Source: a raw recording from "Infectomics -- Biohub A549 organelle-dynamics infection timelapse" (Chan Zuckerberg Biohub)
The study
Live A549 human lung adenocarcinoma cells carrying fluorescent reporters were imaged in 3D over time on Mantis, a combined label-free and light-sheet microscope. Three conditions were filmed, 81 fields each: uninfected (well B2), Dengue virus at MOI 5 (B3) and Zika virus at MOI 5 (B4).

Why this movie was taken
It is one of many fields collected as a resource on cell and organelle dynamics during infection, and was not chosen for what it shows. This field is from the uninfected control, with no virus or vehicle added. Left panel: fluorescence, green = CAAX-mScarlet (plasma membrane), magenta = H2B-IFP (nucleus). Right panel: label-free phase of the same field, one plane. No channel reports infection. 0.260 µm per pixel; 11 frames, 120 min apart, from 5 h to 25 h after the other wells were infected (taking the archive's 'hours post perturbation' as the first frame). The fluorescence is a projection that may not span the cells' whole depth, shown with fixed contrast and gamma 0.7; the brightest parts can saturate. Bleaching, drift and focus were not corrected. Fields of one well can overlap, so they are not independent replicates.

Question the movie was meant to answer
Without virus, what do the shape, position, number and membrane and nuclear appearance of the cells do over these 20 h, as a baseline for the infected wells?

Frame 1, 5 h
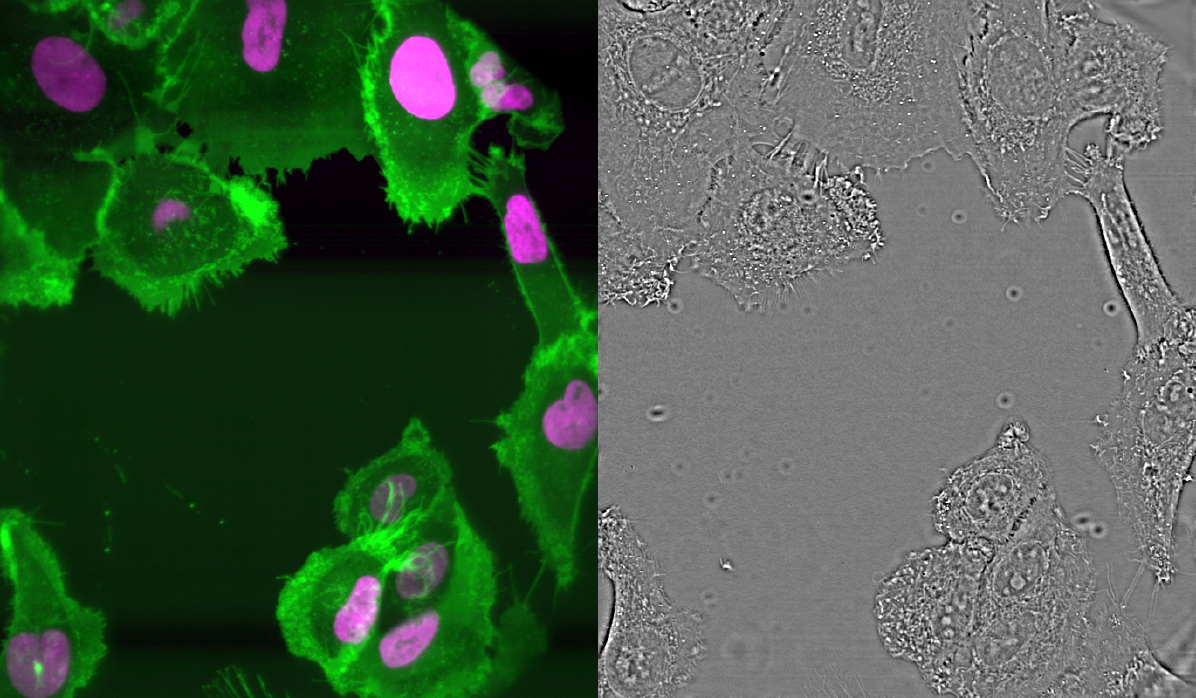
These A549 cells are an epithelial tumour line derived from human lung adenocarcinoma. They adhere, crawl by pushing out actin-driven protrusions, and divide roughly once a day in culture. CAAX-mScarlet is anchored by its lipid tail in the inner leaflet of the plasma membrane, so it outlines ruffles, spikes and contacts; H2B-IFP is built into nucleosomes and reports chromatin shape and mitosis. With no virus present, the movie tests how much moving, dividing and reshaping healthy cells do on their own.

The population is now subconfluent and in interphase: chromatin is decondensed in most nuclei, phase shows nucleoli, and no mitotic figure is visible. Cells border a large open area, which gives them room to migrate. Their free edges carry fine spikes, either filopodia or retraction fibres, and one cell has a dense membrane patch, probably ruffles, on its gap-facing side. A stretched cell spans two neighbours, while the lower cells stay packed together. Membrane lines cross several nuclei, suggesting nuclear grooves or overlying surface folds, which a projection cannot separate. One cell at the upper right has a lobed or fragmented nucleus, so abnormal nuclei already belong to the baseline. Membrane specks on the bare substrate may be remnants shed by passing cells.

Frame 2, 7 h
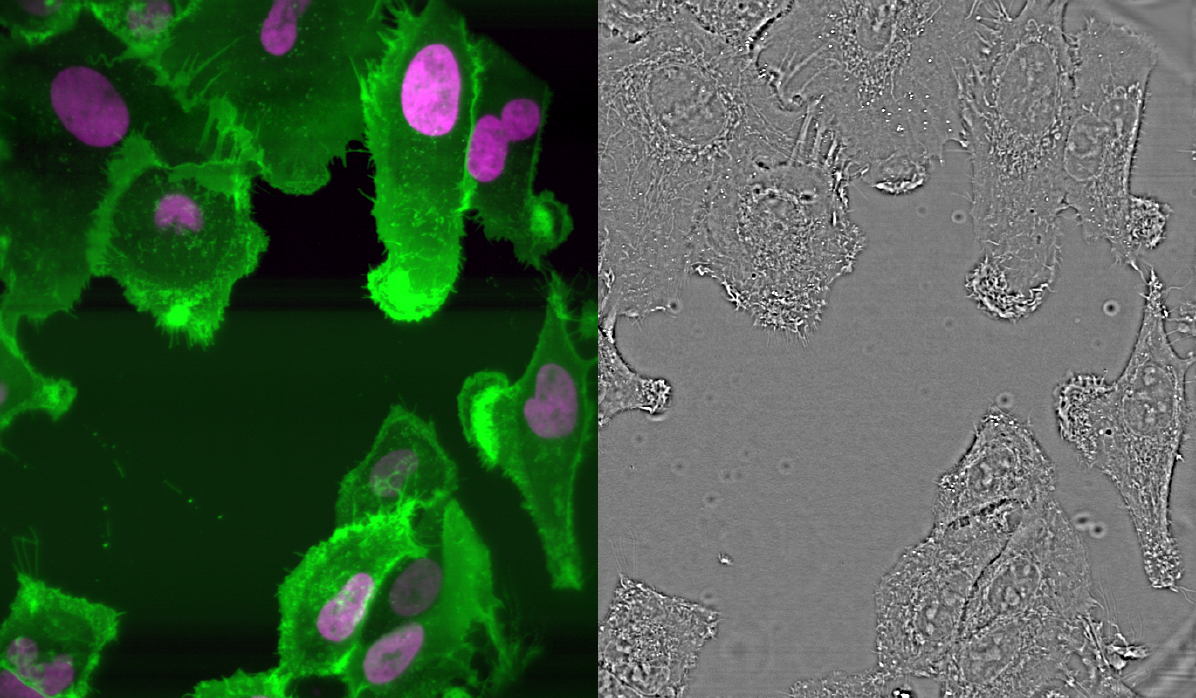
The cells are now polarising into the gap. The large-nucleus cell has advanced its front by about one nuclear length while its nucleus moved much less, so it stretched into a column capped by dense membrane folds, which phase shows as ruffles. This fits actin-driven protrusion, probably Rac-dependent, running ahead of the cell body. The smaller cell beside it shifted its dense patch from one side to its lower edge, a change of front, and the right-hand cell opened a ruffled lobe onto bare substrate. At the left edge, a new cell pushes a ruffled tip into the field.

The bridge between the upper cells and the right-hand cell is gone. Two smooth nuclear bodies now lie side by side at the upper right. They are closer to where the lobed nucleus was at 5 h (about 14 µm) than to the bridge cell's nucleus (about 25 µm), so they are probably that lobed nucleus, reshaped; the bridge cell may have left the field, but two hours is too long to be sure. Their diffuse chromatin gives no sign of apoptosis. At the lower left, a cell pulled in its long extension, leaving thin fibres.

The cluster barely moved. Membrane lines have left one of its nuclei, favouring transient folds there. No mitosis is visible.

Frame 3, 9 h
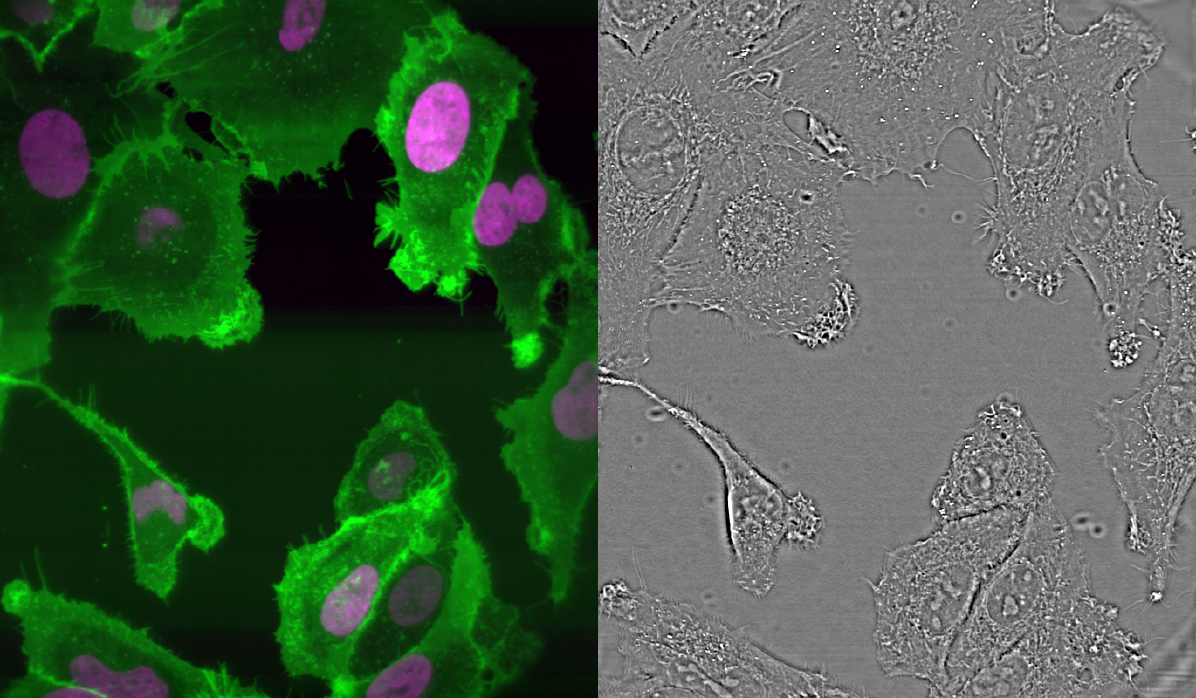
The cells are now switching between advance and retraction, and the fastest mover is a newcomer. The cell whose ruffled tip entered at the left edge has probably crawled into the gap: its nucleus has moved several nuclear lengths, about 50 µm in two hours, a thin tail still trails back to that edge, and a ruffled lobe projects from one side. This suggests strong front protrusion with slow rear release.

The large-nucleus cell did the reverse of its last step. Its front withdrew slightly and broke into small ruffles while its nucleus moved forward, shortening the column, perhaps by actomyosin contraction. The right-hand cell lost its ruffled lobe and its nucleus shifted away, so ruffling does not guarantee advance. The smaller cell spread, and gaps opened along its upper contact.

The paired smooth nuclear bodies advanced together within one cell, favouring a binucleate cell or one with a lobed nucleus over two separate cells. The cluster stayed put, so these movements are not drift. No mitosis is visible.

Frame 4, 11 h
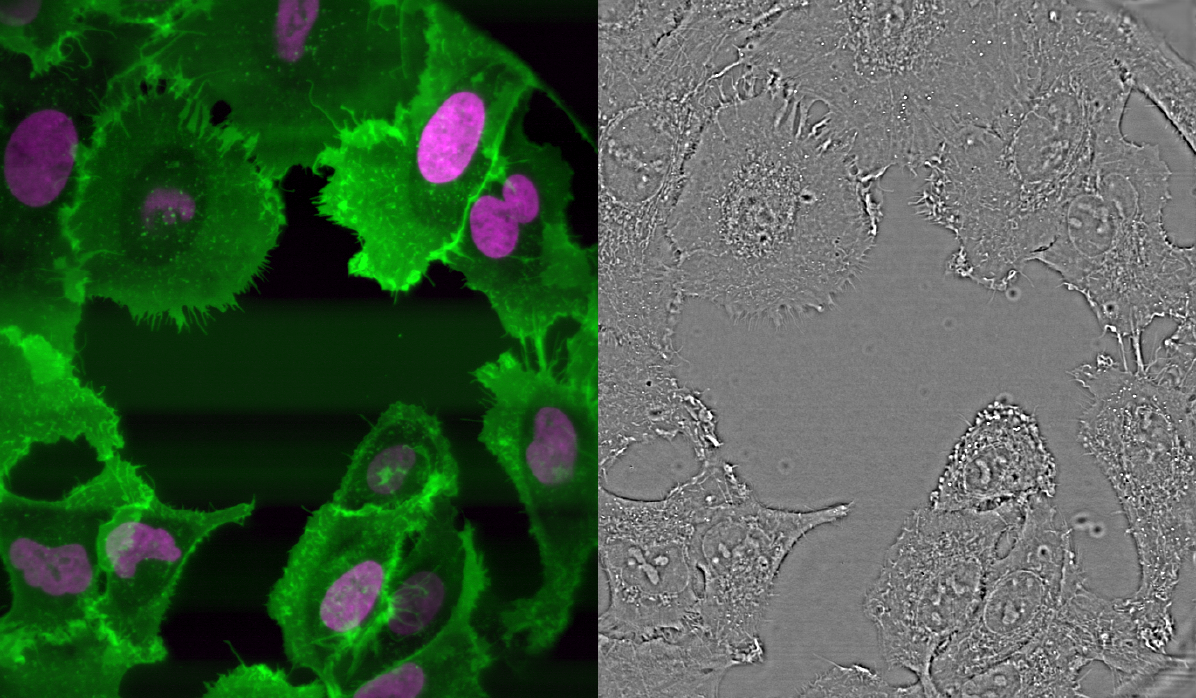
The cells are now rebuilding contacts and turning their fronts. The large-nucleus cell changed direction: its narrow column became a broad, spiky lamella reaching sideways toward the smaller cell, so the gap between them narrowed while its nucleus shifted little. The smaller cell lost the dense ruffled patch at its lower corner and spread into a disc with a long spiky free edge; a narrow ruffle remains on the side facing the large-nucleus cell, and much of the hole along its upper contact has closed. This looks like a partial loss of polarity, perhaps as Rac activity spread more evenly around the rim.

The fast newcomer, probably recognisable by its notched nucleus, stopped crossing the gap and now abuts a cell with a lobed nucleus, probably one that moved up from the lower left. A ruffled sheet entering from the left edge joins them around a bare patch.

The binucleate or lobed cell spread out, and strands now link it to the right-hand cell, whose nucleus moved back toward the gap. The cluster's top cell has a rougher, higher-contrast margin in phase, but its nucleoli persist, so it is not in mitosis. No mitosis is visible elsewhere.

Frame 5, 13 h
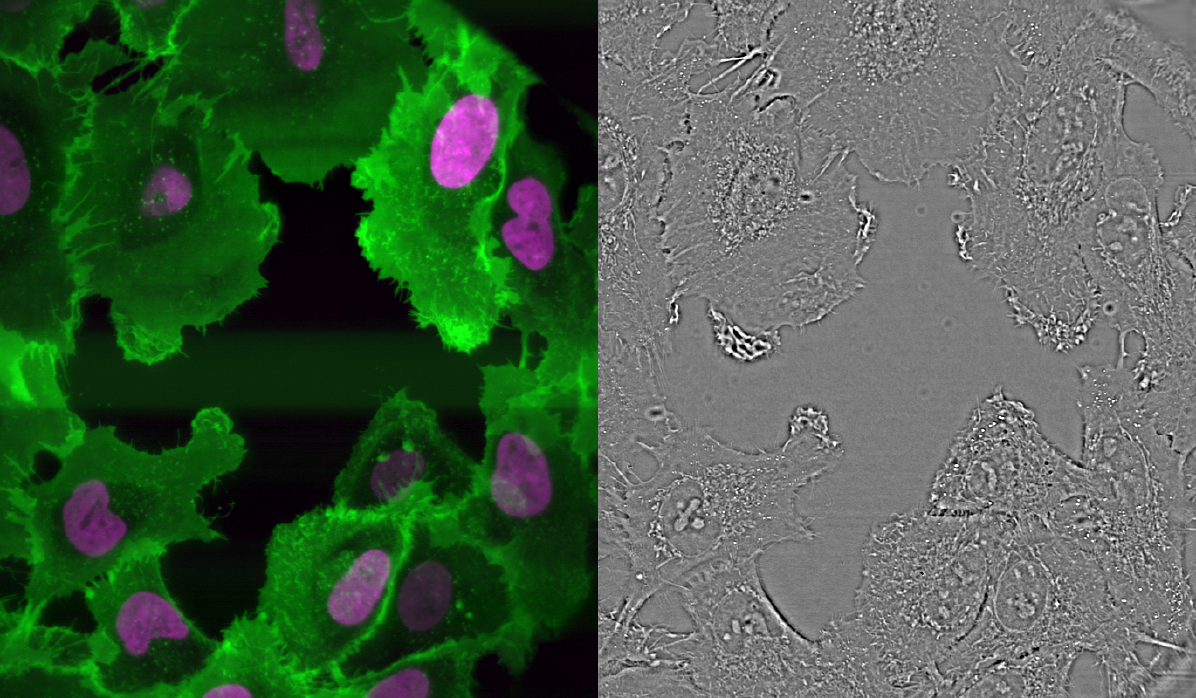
The cells are now re-polarising and knitting together around the gap. The disc-shaped cell changed its front again: most spikes on its free edge are gone, and membrane folds are concentrated in a ruffled lobe at its lower corner, while the side facing the large-nucleus cell keeps a smaller ruffle. The spiky disc was therefore a passing state, and protrusive signalling, probably Rac-dependent, has shifted to a new site. The large-nucleus cell withdrew its sideways lamella and pushed down into the gap while its nucleus moved only a few micrometres sideways, away from the withdrawn lamella, so its front advanced without its body.

At the lower left, one cell extends a broad arm with a ruffled tip into the gap, and the bare patch has nearly closed. By nuclear shape and H2B level, this is probably the lobed-nucleus cell, and the notched newcomer has dropped back below it. The right-hand cell moved against the cluster, whose top cell spread into a triangle with a calmer margin and rounded membrane bodies beside its nucleus, perhaps endosomes or surface folds. Above the disc cell, contacts gaped and left strands. The paired nuclear bodies stay together; no mitosis is visible.

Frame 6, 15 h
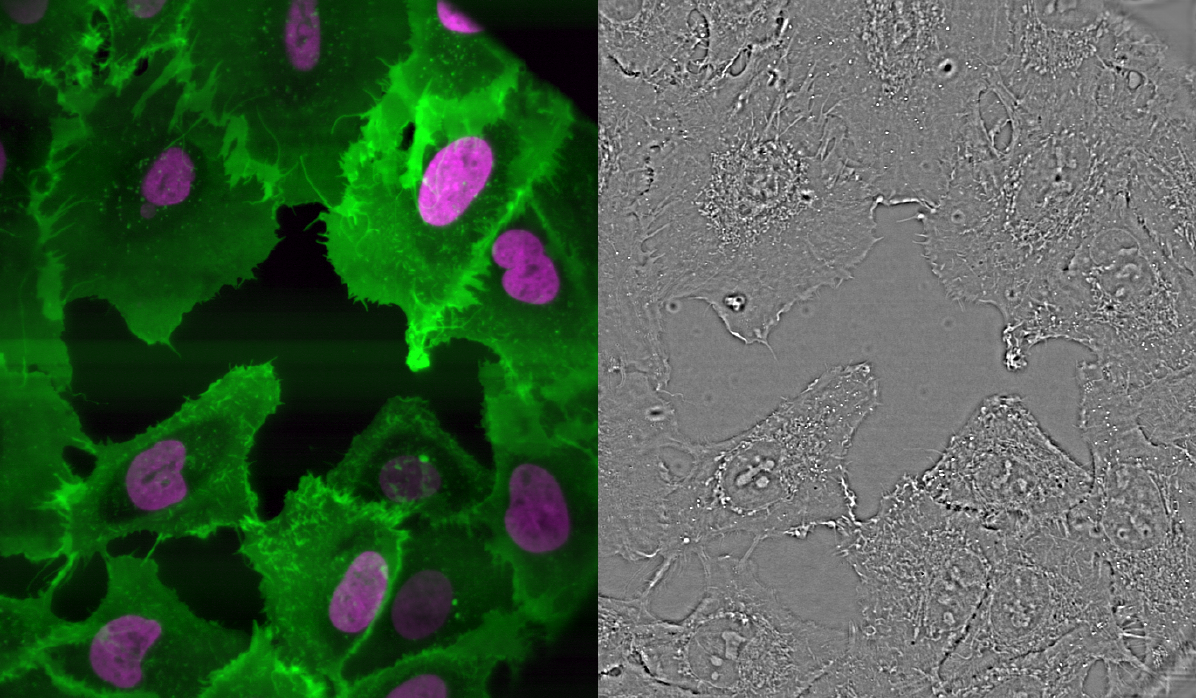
The cells are now closing the gap by bringing their bodies up behind earlier protrusions and joining at the sides. The lower-left cell's nucleus followed the arm seen at 13 h; the arm lost its ruffled tip and widened into a wedge. The cell's side now touches the cluster, cutting off a bare pocket behind it, while its lower neighbour moved away and left strands, so that contact loosened.

The large-nucleus cell's nucleus also advanced, but its front narrowed to a ruffled stub as its sides spread over the bare substrate and met the cell above. Beside it, the binucleate or lobed cell moved its paired bodies forward together and spread a smooth lamella to the right-hand cell. The lamella's concave edge suggests a tensed actin cable.

The disc cell's ruffled lobe collapsed to a thin point, so its re-polarisation did not last, though its upper contacts tightened. One of the triangular cell's two bright membrane bodies is gone. No mitosis is visible.

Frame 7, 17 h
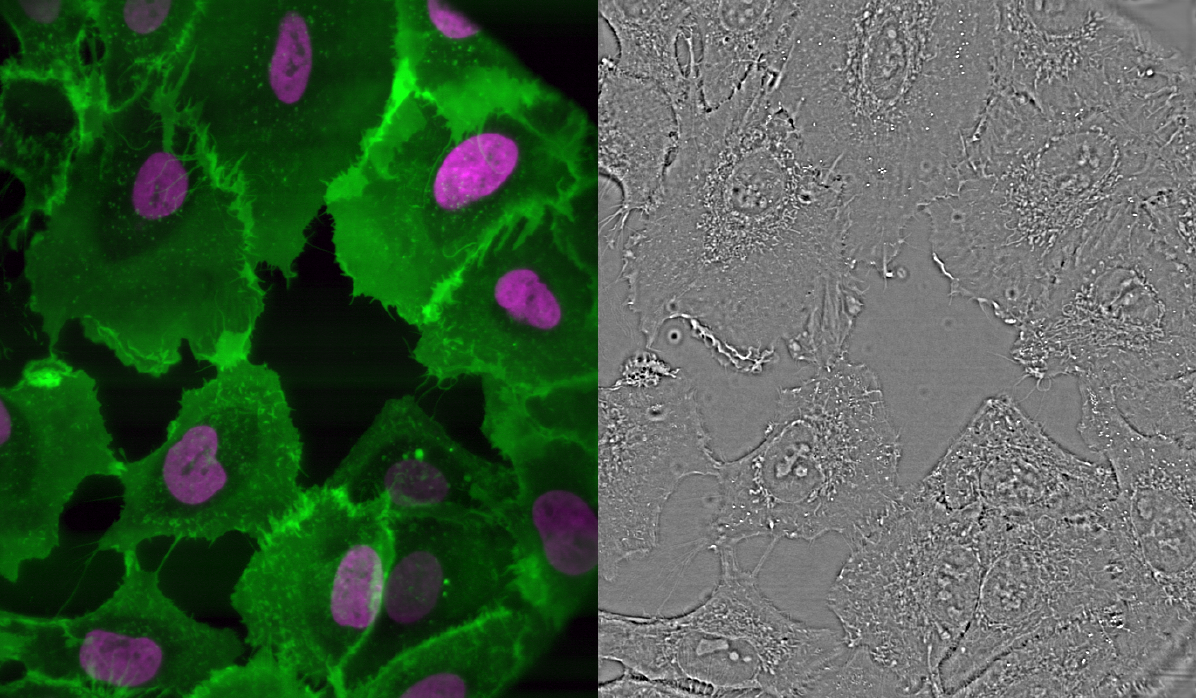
The cells are now subdividing the gap by meeting across it. The disc cell rebuilt a broad front from the thin point, with ruffles folding back in phase, and one corner joins the wedge-shaped cell, whose nucleus moved further in as its tip broadened. This new contact splits the open space. The cell above also pushed a sheet with its nucleus following, filling the notch between the disc cell and the large-nucleus cell.

The large-nucleus cell lost its ruffled stub and many of its dorsal folds and flattened into a smooth lamella. Its nucleus rotated and drew back, consistent with spreading without net advance. The binucleate or lobed cell moved its paired bodies toward the gap and bulged past its former concave edge; fine fibres reach the triangular cell.

Contacts loosened elsewhere, with bare substrate opening beside the disc and left-edge cells. The triangular cell again has several membrane bodies, and a cluster neighbour has some too, favouring turnover of endosome-like compartments. No mitosis is visible.

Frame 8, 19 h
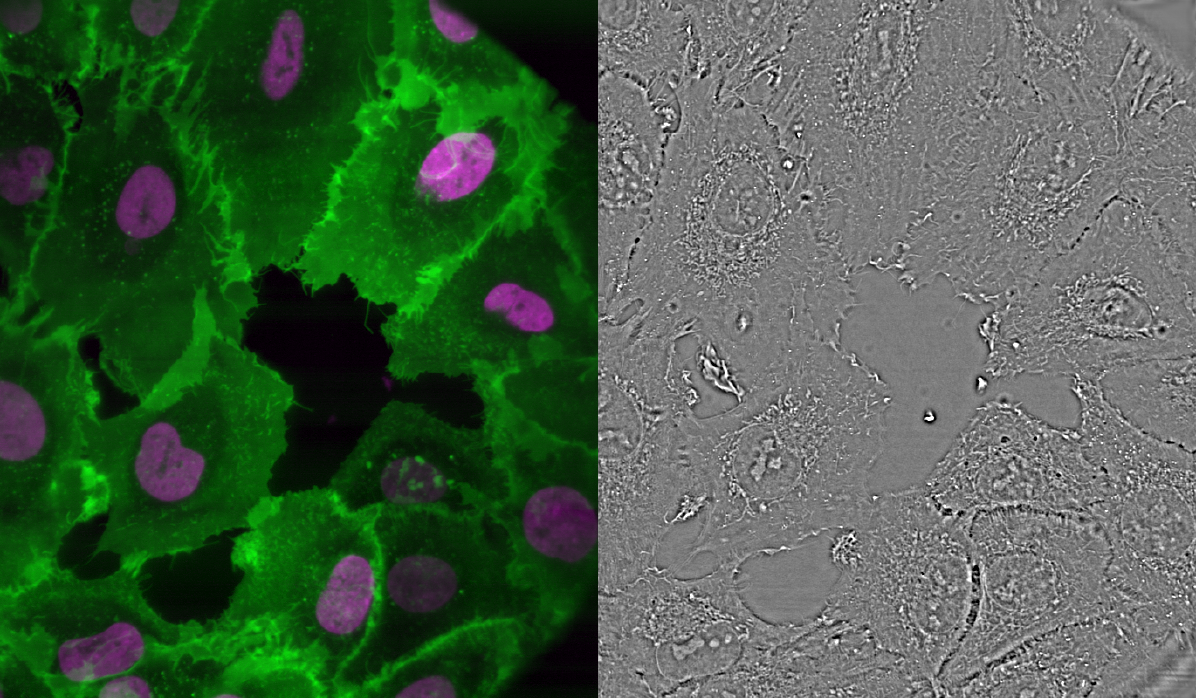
The cells are now sealing the gap by sliding over or under one another as well as meeting edge to edge. The disc cell's front continued down onto the wedge-shaped cell, and a smooth crescent of stronger CAAX signal marks where their membranes stack. Such overlap implies incomplete contact inhibition. Where the wedge cell meets the cluster, the membrane is dense and ruffled in phase. Where a slit of bare substrate remains, the disc cell still ruffles, suggesting that protrusion persists at free edges.

The wedge cell's nucleus backed away from the gap and turned while its front held, and the left-edge cell's nucleus moved in, nearly closing the space between them. The cell above filled the notch, and the binucleate or lobed cell spread further into the gap as the large-nucleus cell's lower front narrowed. Together these steps halved the bare substrate in the field, from about 16% to 8%.

The triangular cell's membrane bodies multiplied over its nucleus, so they accumulate as well as turn over. The faint round H2B body, about 4 µm across, that has stayed beside the disc cell's nucleus since 7 h fits a micronucleus. No mitosis is visible.

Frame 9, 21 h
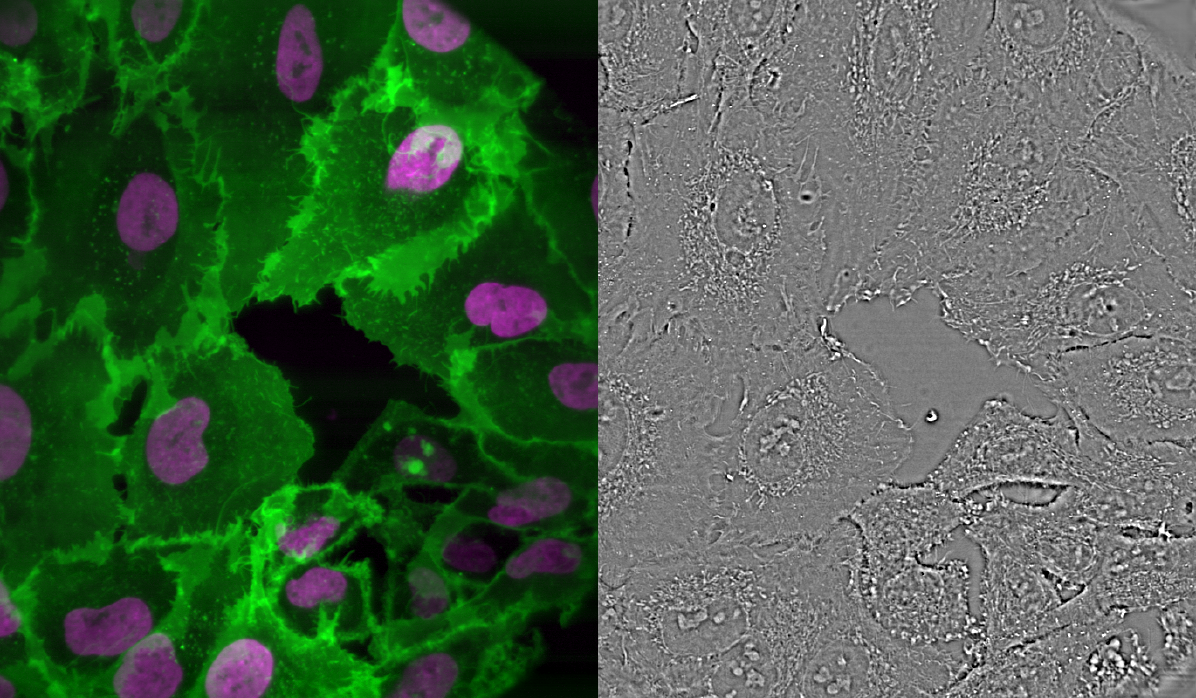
The cluster and its right-hand neighbour have now divided: three adjacent cells have each probably been replaced by two daughters. The bright-H2B cell gave way to two smaller bright nuclei, its dim neighbour to two dim ones, and the right-hand cell to two of similar brightness. In each case the daughters' summed H2B roughly equals the parent's (about 0.9 to 1.1 times), which favours division over immigration, though mitosis itself fell between frames. The bright pair's compact bodies, dense CAAX rims and fibres suggest incomplete respreading after mitotic rounding, which probably also opened the bare slits between the daughters. Near-synchronous division could reflect shared ancestry, since sister cells tend to have similar cycle lengths (PMC7018508), or chance. Beyond the cluster, at the field's edge, phase shows a patch of large blebs with no nucleus in view, so a respreading cell and a dying one cannot be told apart.

Around them, migration kept closing the gap. The wedge cell advanced, and the pocket between it and the cluster filled. The large-nucleus cell spread a broad spiky front, apparently overlapping the binucleate or lobed cell, which itself extended toward the triangular cell. The smooth disc-wedge crescent broke into ruffled patches that still mark overlap. The triangular cell's membrane bodies became fewer and larger, consistent with fusion or clustering.

